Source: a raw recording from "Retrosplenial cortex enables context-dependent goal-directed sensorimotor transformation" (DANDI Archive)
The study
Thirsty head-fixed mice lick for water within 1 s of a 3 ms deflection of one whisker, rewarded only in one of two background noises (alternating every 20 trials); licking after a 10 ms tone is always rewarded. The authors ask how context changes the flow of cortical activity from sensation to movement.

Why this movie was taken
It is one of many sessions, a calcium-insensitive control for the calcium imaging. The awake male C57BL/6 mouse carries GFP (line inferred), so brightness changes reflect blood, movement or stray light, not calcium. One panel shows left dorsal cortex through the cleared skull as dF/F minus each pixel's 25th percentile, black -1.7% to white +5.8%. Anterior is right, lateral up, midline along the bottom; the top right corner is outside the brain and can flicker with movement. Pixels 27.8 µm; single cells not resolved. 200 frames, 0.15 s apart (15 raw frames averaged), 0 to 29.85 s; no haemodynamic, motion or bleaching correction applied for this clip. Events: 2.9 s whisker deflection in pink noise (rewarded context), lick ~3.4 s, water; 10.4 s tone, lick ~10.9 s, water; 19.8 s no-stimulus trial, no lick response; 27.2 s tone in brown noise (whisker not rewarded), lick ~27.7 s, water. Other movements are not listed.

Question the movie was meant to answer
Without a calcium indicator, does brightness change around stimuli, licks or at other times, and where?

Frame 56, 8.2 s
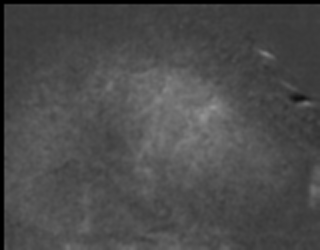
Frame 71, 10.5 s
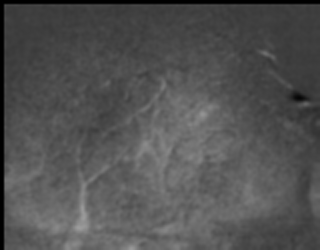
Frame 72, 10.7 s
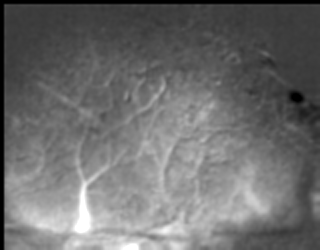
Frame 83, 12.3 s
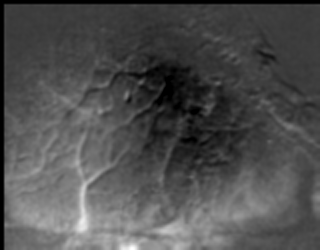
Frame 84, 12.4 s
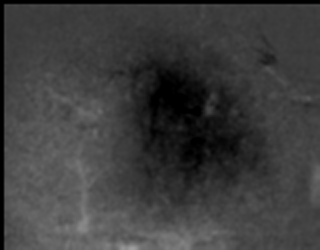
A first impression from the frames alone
A focal frontal streak appears in the first frame of the pre-lick surge and could pass for premotor activation. At 10.7 s, and also at 3.1 s, a compact bright streak stands out in medial frontal cortex. By the next sampled frame (10.9 and 3.3 s) it is part of a broader frontal brightening; it is fainter at 27.4 s. The notes mention only broad frontal brightening. GFP does not report calcium, so this is not a calcium signal. Inference: a frontal vein empties, or bone and tissue move into focus. It matters because the study follows signal flow from sensory to frontal motor areas, and this shape, place and timing before the lick could be misread as local motor preparation.

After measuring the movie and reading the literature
Frontal pre-lick flash looks like a draining vein
Around each of 11 licks in five recordings from three mice, a streak at the front of the brain image brightened, usually just before the tongue reached the spout; two of the mice carry no calcium sensor, and its forked shape suggests a draining vein rather than nerve cells preparing a movement, though the cause was not tested.

What cannot be tested comes first. The files hold no raw fluorescence, vessel map, reflectance channel or movement trace, so neither the vein nor its emptying was measured directly.

What is seen is solid. At 3 of 3 licks in this GFP mouse a narrow oblique band near the midline of frontal cortex stands out by about 1% dF/F. With its position learned only from the other two events it reaches 0.95-1.04%, and none of 1,296 other placements matches it. It is flat through the quiet stretch with a no-stimulus trial.

The first description needs correcting. Broad frontal brightening is already 89-100% complete in the streak's peak frame, so the streak does not lead it. The streak weakens but persists. It is strongest, not faintest, at the third lick, one frame after the sampled one.

It repeats. Counting all movies, it appears at 11 of 11 licks in 5 movies of 3 mice, including a GCaMP6f mouse, and also at two unlisted events. The evidence is uneven: in PB201 and RD043 it is distinctive, in PB191 nearby places are as bright. It is absent at RD043's no-lick whisker trial, and a GCaMP6f mouse without lick responses shows a frontal vessel-shaped line that is dark while cortex is lit.

A forked shape at a fixed place, rising with the posterior midline vessel in 5 of 6 events of PB201, makes a vessel the best structural reading. Why it brightens is less certain. Blood loss is favoured because the streak is a ridge without a dark partner and rises before relief-like texture in 5 of 6 events. Against this, all signals rise in one frame in the remaining event, and streak and texture correlate at 0.74-0.78. Displacement probably contributes. A third possibility is light added everywhere and divided by the low baseline of a dark vessel.

The premotor worry is limited. The streak needs no calcium indicator and, at the whisker trial, appears roughly 250-400 ms after the stimulus, beyond the paper's 120 ms window and its mean jaw opening of 103 ms; jaw timing in these trials is unknown. Later, lick-aligned frontal signals would be exposed.

The kind is known: draining veins lose haemoglobin early at locomotion onset (PMC11931294), GFP can change in vessel-like patterns (PMC12119086), and tdTomato mice show frontal signals in a related licking task (PMC8285666). What remains new is the frontal site and licking. A lick-aligned session average with a vessel map and reflectance would decide the cause.

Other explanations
1. Displacement or defocus moving a fixed dark vessel or bone edge: about 25% as main cause. For: relief in the same movement, correlation 0.74-0.78, fully simultaneous in 1 of 6 events. Against: no bright/dark pair, streak first in 5 of 6. A mixture is likely.
2. Scattered or stray light divided by a low baseline: about 10%. dF/F divides by each pixel's own F0, so a uniform added light would look brightest over dark vessels. Against: the limbs and vessels follow different time courses. Not excludable without raw fluorescence.
3. Fixed skull or window feature without a vessel: about 7%. Against: forked, and midline-directed streaks in other mice.
4. Neural activation seen by a non-calcium route: about 3%. Against: narrow forked shape, rise within one or two frames, together with the posterior midline vessel.
5. Display clipping or splice: rejected; 0-2% saturation and a two-frame rise at the first tone.

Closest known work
Nearest: PMC11931294 (opened, passages). Large veins draining to the sagittal sinus, and meningeal veins, lose haemoglobin early at locomotion onset in awake head-fixed mice. Same: early blood loss in midline draining veins at movement. Differs: absorption imaging, somatosensory cortex, locomotion. Left as new: a frontal vessel, licking, and fluorescence without a calcium sensor.
PMC12119086 (opened, passages): GFP rises about 1% at locomotion onset, mainly attributed to blood occlusion; some changes look like overlying vessels; chewing and licking are named as strong drivers of brain movement. Differs: mainly two-photon in V1/ACC, no frontal vein at licking.
PMC8285666 (opened, passages): whisker-to-lick task, widefield; tdTomato controls show some positive midline and frontal signals, smaller than calcium. Differs: no vein described in the passages read.
PMC4466257 (opened, passages): frontal tributaries and rostral rhinal veins join the sagittal sinus in the mouse; anatomy only.
PMC4181491 (not opened, abstract opening): most dural vessels constrict during locomotion.

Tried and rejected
PB201's template at fixed coordinates did not match other mice (maximum 0.46), as expected if vessels differ between mice; replaced by per-mouse regions with held-out events. First RD045 region missed its vessel, redone. Principal components did not separate vessel brightening from displacement. My earlier reading that rec_16214181 showed no separable streak was changed by the carried-over region, with the caveat that neighbouring places are as bright. 'Fainter at the third lick' rejected. A search for abdominal-pressure brain motion gave no usable paper.
Excerpting and processing: percentile subtraction is constant in time and 0.8 px smoothing is far narrower than the streak, so neither makes the flash; 15-frame averaging blurs onset order and made the third lick look faint. Division by F0 could exaggerate vessels. Blood signals remain because no haemodynamic correction was applied. The clips are 30 s excerpts, so licks were not sampled from whole sessions.

